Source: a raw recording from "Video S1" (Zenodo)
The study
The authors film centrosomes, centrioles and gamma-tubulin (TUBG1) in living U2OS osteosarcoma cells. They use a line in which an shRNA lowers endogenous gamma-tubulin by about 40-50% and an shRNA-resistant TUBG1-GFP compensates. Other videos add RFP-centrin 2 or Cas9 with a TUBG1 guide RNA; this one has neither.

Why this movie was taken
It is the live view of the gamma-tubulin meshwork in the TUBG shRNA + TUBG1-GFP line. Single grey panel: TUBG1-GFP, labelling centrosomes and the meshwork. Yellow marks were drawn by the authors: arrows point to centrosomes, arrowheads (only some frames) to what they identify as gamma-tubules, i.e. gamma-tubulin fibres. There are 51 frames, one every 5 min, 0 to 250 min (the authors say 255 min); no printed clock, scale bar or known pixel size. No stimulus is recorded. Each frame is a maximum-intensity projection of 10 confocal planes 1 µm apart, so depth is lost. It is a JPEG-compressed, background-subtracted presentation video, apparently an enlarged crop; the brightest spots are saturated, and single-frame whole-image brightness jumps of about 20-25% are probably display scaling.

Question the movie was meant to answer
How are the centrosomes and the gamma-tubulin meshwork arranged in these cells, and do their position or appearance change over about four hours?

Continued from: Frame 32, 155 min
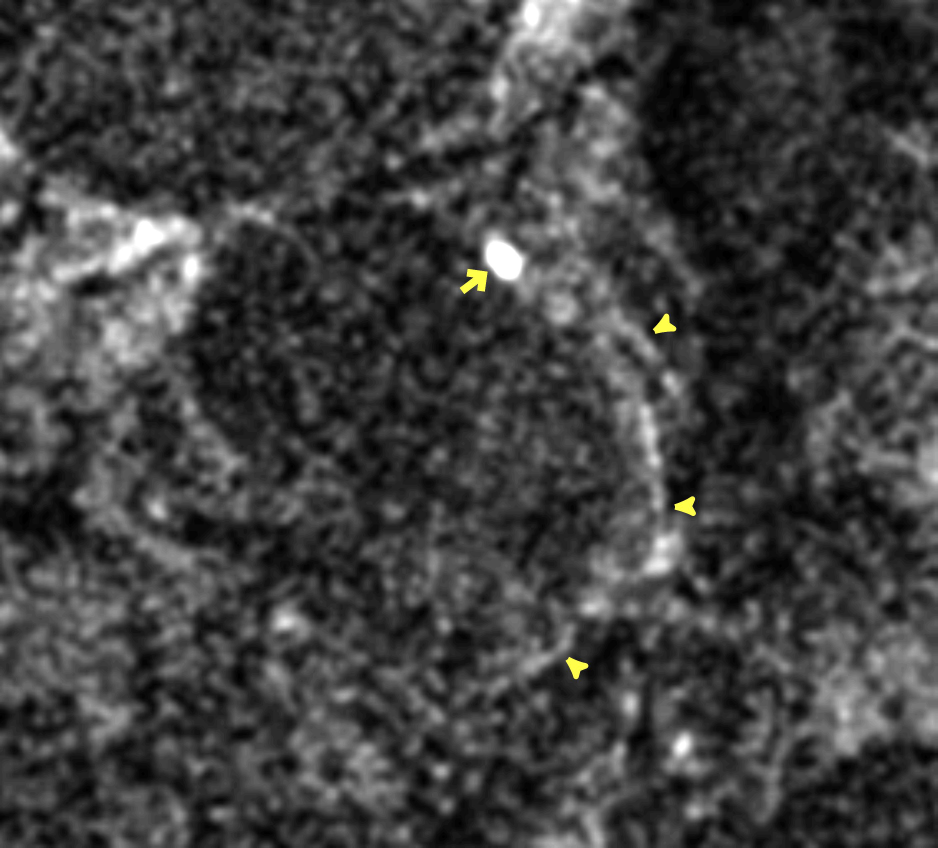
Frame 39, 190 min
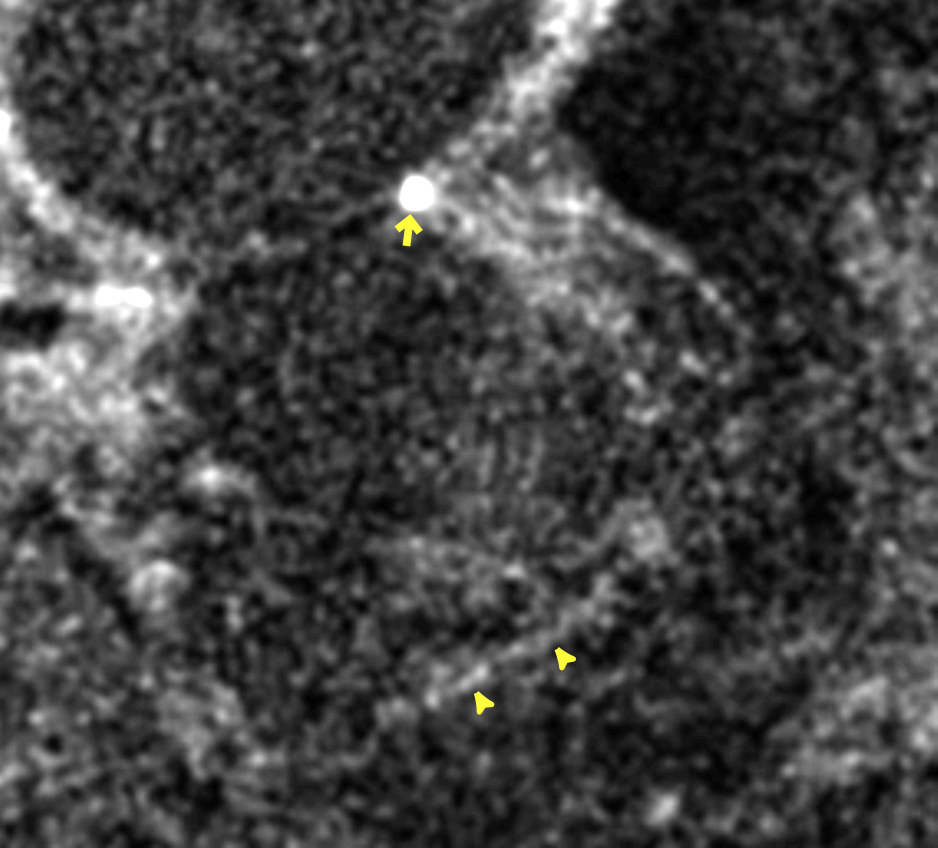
The centrosome rounds the nucleus into the narrow cytoplasm facing the neighbouring nucleus, while the gamma-tubulin arc behind it loses its middle and a gamma-tubulin haze spreads over the half of the nucleus facing that arc. The centrosome advances throughout, with its largest step at 160-165 min; the long-looking step at 185-190 min is partly a shared shift. It looks rounder from about 170 min, probably because the centriole pair has tilted; separation is still not visible.

From 160 min the nuclear half next to the arc brightens by roughly 40% relative to the neighbour's nucleus, and stays so, while the other half changes little. Cytoplasm may be sliding over a tilting or indenting nucleus, or gamma-tubulin may be accumulating inside it, since gamma-tubulin also occurs in U2OS nuclei (PMC6214090); a projection cannot separate these.

The line along the side of the nucleus breaks up at 160 min, partly returns at 165 min, stays beaded to about 180 min, then fades into patches. The rear strand in the cytoplasm outlasts it, dim at 170 min and clear again by 175 min. Near the centrosome, strands fan backward by 185-190 min; the outermost borders a dark gap and may be a cell edge. Continued travel despite the broken arc argues against a need for one continuous visible fibre, though local fibres or unlabelled microtubules could act. The small focus drifts farther away, so it still does not follow.

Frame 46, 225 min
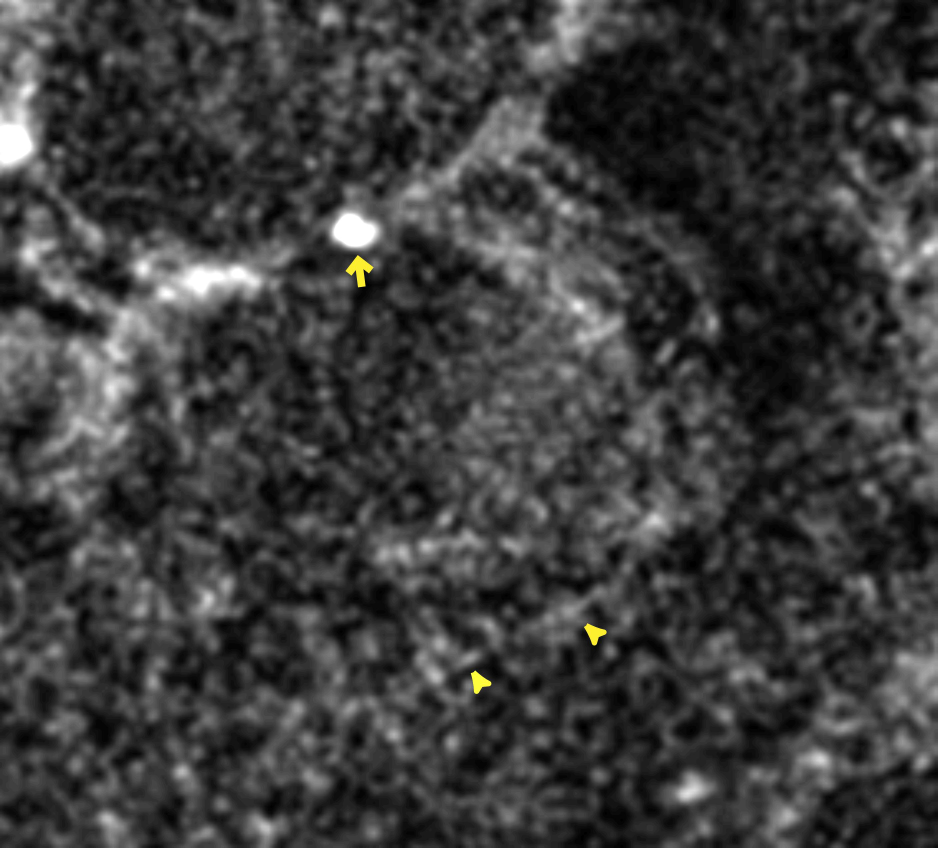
The centrosome moves deeper into the narrow cytoplasm between the two nuclei and slows, while bright cytoplasm from the opposite flank extends toward it. Its steps shrink unevenly after 200 min, and it is almost still between 220 and 225 min. Crowding between the nuclei could resist it, or the pulling forces may be nearing balance, but one short pause cannot decide. The centrosome looks elongated again from 220 min and lobed at 225 min, suggesting that its centriole pair has tilted or separated slightly.

Ahead of it, gamma-tubulin forms a wedge by 210 min that a thin line nearly joins to the centrosome at 215-220 min. This could be a fibre, or cytoplasm squeezed between nuclei. Behind it, gamma-tubulin again follows the nuclear edge at 215 min but is patchy by 225 min, so the broken middle re-forms only briefly; arc continuity still does not predict speed. The haze over the arc-side half of the nucleus persists to 225 min. The rear strand flickers but persists, lying in the cytoplasm clear of the nuclear edge. The small focus stays far behind, and a very bright body beside the neighbour's nucleus may be that cell's centrosome.

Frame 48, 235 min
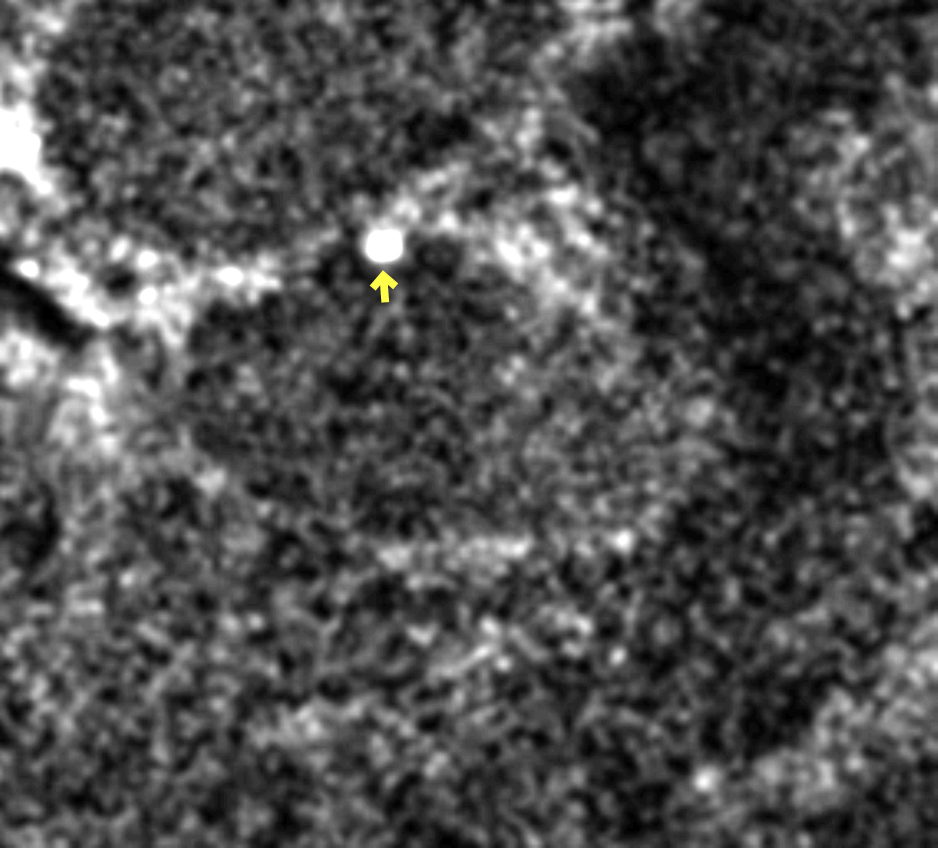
The centrosome stops advancing and backs up, its first clear reversal since it began travelling. It first drops toward the nucleus by 230 min, then retreats along the nuclear edge by 235 min. The small focus and nearby cytoplasm shift slightly the same way, so some of the retreat may be shared drift, but the line on the far nuclear edge hardly moves. Opposing microtubule forces may have shifted balance, or the nucleus and crowded cytoplasm may have pushed the centrosome back. It is round again, so the lobed shape did not lead to visible centriole separation.

Gamma-tubulin thickens on the side it is retreating toward and touches the centrosome by 235 min, although the frame is brighter overall. The marked rear fibre is long and nearly continuous at 230 min, then fragments, so its continuity does not track the reversal simply. On the opposite flank, the cleft sharpens and cytoplasm encloses a small dark pocket, possibly a vacuole or a gap between cell edges.

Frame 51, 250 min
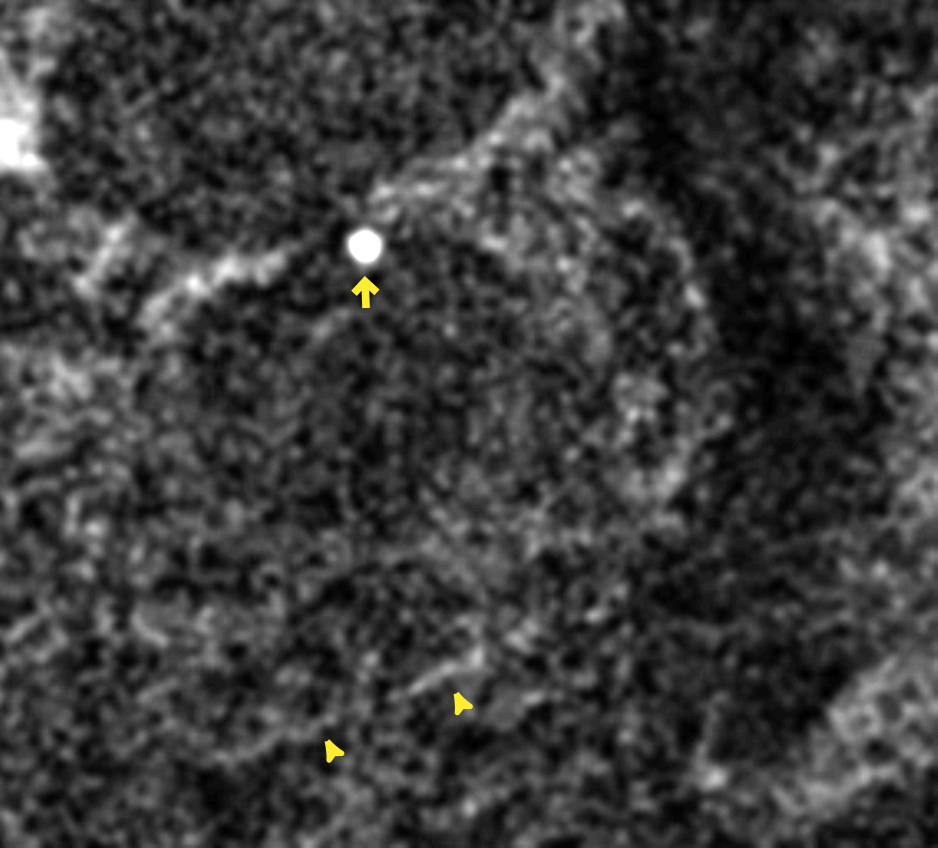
The centrosome resumes its earlier direction, so the reversal was brief. It barely moves by 240 min and creeps forward by 245 min, while the small focus and both sides of the nucleus stay nearly still, making shared drift an unlikely cause; most of its last small step to 250 min is shared with the nucleus. It remains a single round body, and the opposing forces, probably microtubule-based, may have shifted again. It approaches the wedge of gamma-tubulin ahead, but a dark gap still separates them.

Behind it, the thick gamma-tubulin becomes diffuse at 240 min. By 245 min a thin line runs back from the centrosome along the neighbouring nucleus, broadening into a band by 250 min; this could be a fibre or cytoplasm squeezed between nuclei. The marked rear fibre is long at 240 min, weak at 245 min and segmented at 250 min, while the far nuclear line and most of the haze over the nucleus fade by 250 min. None of these predicts the renewed advance.

On the opposite flank, the cleft and dark pocket disappear by 250 min as the bright bridge breaks up. Over 250 min, an interphase centrosome travels around its nucleus through a meshwork that repeatedly remodels.

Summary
This interphase U2OS cell concentrates TUBG1-GFP at its centrosome, where gamma-tubulin complexes normally template microtubules. More lies in cytoplasm and in changing bands and strands around an intact, gamma-tubulin-poor nucleus. The authors propose that such strands link the envelope to the centrosome, while forces on microtubules, unlabelled here, probably also act.

From 0 to 35 min the centrosome shifts only slightly as gamma-tubulin beside it thins, breaks and realigns. From about 45 min it travels along the nuclear edge, advancing at a fairly even pace while the arc around it repeatedly assembles and fragments. An apparent slowing at 150-155 min is a shared shift of the cells. From 160 min a gamma-tubulin haze covers the half of the nucleus facing the arc, fading by 250 min. The centrosome reaches the narrow space between two nuclei by 190 min, slows after about 200 min, nearly stops at 220-225 min, backs up by 235 min, then creeps forward again, mainly by 245 min. It never visibly resolves into two centrioles. It covers roughly a third of the projected nuclear outline, with no sign of mitosis.

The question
The movie answers this partly. Position is clear: the centrosome moves from one nuclear flank (0 min) along the edge (60, 130 min) into the space between nuclei (190, 250 min). Appearance also changes: it alternates between elongated (0, 130 min) and round (190, 250 min), and the meshwork shifts from a broad band (0 min) to a band trailing the centrosome (130 min) and to a rear strand in the cytoplasm, away from the nuclear edge (190 min), segmented by 250 min.

Whether the strands are true fibres attached to the centrosome or envelope, or guide movement, stays unresolved. Projection, focus and display scaling blur this, and one cell without a control cannot show cause.

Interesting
1. The centrosome stays near the nuclear edge, then pauses and reverses. In other cells, dynein at the cell cortex and on vesicles pulls centrosomes through microtubules (PMC7348834), and in G2 dynein recruited to nuclear pores keeps them near the nucleus (PMC2850381). Either could act here, with crowding between nuclei opposing it; nuclear rotation could contribute. The path is certain, the mechanism speculative. Test: track nuclear landmarks and microtubules, then acutely inhibit dynein or depolymerise microtubules.

2. Movement continues while visible strands fragment (95, 160 min), and stays slow at 215 min as the arc briefly re-forms. Continuous fibres may be unnecessary, or may persist below detection. I am moderately confident in the mismatch. Test: faster volumetric imaging and laser-cutting single strands, with cuts in nearby cytoplasm as controls.

3. A small TUBG1-GFP focus repeatedly dims and returns but does not follow the centrosome. It could be a cytoplasmic cluster, a separated centriole or another cell's centrosome. Independent movement is fairly clear, though continuity through dim frames is uncertain. Test: image it with RFP-centrin 2, a membrane marker and a microtubule regrowth assay.

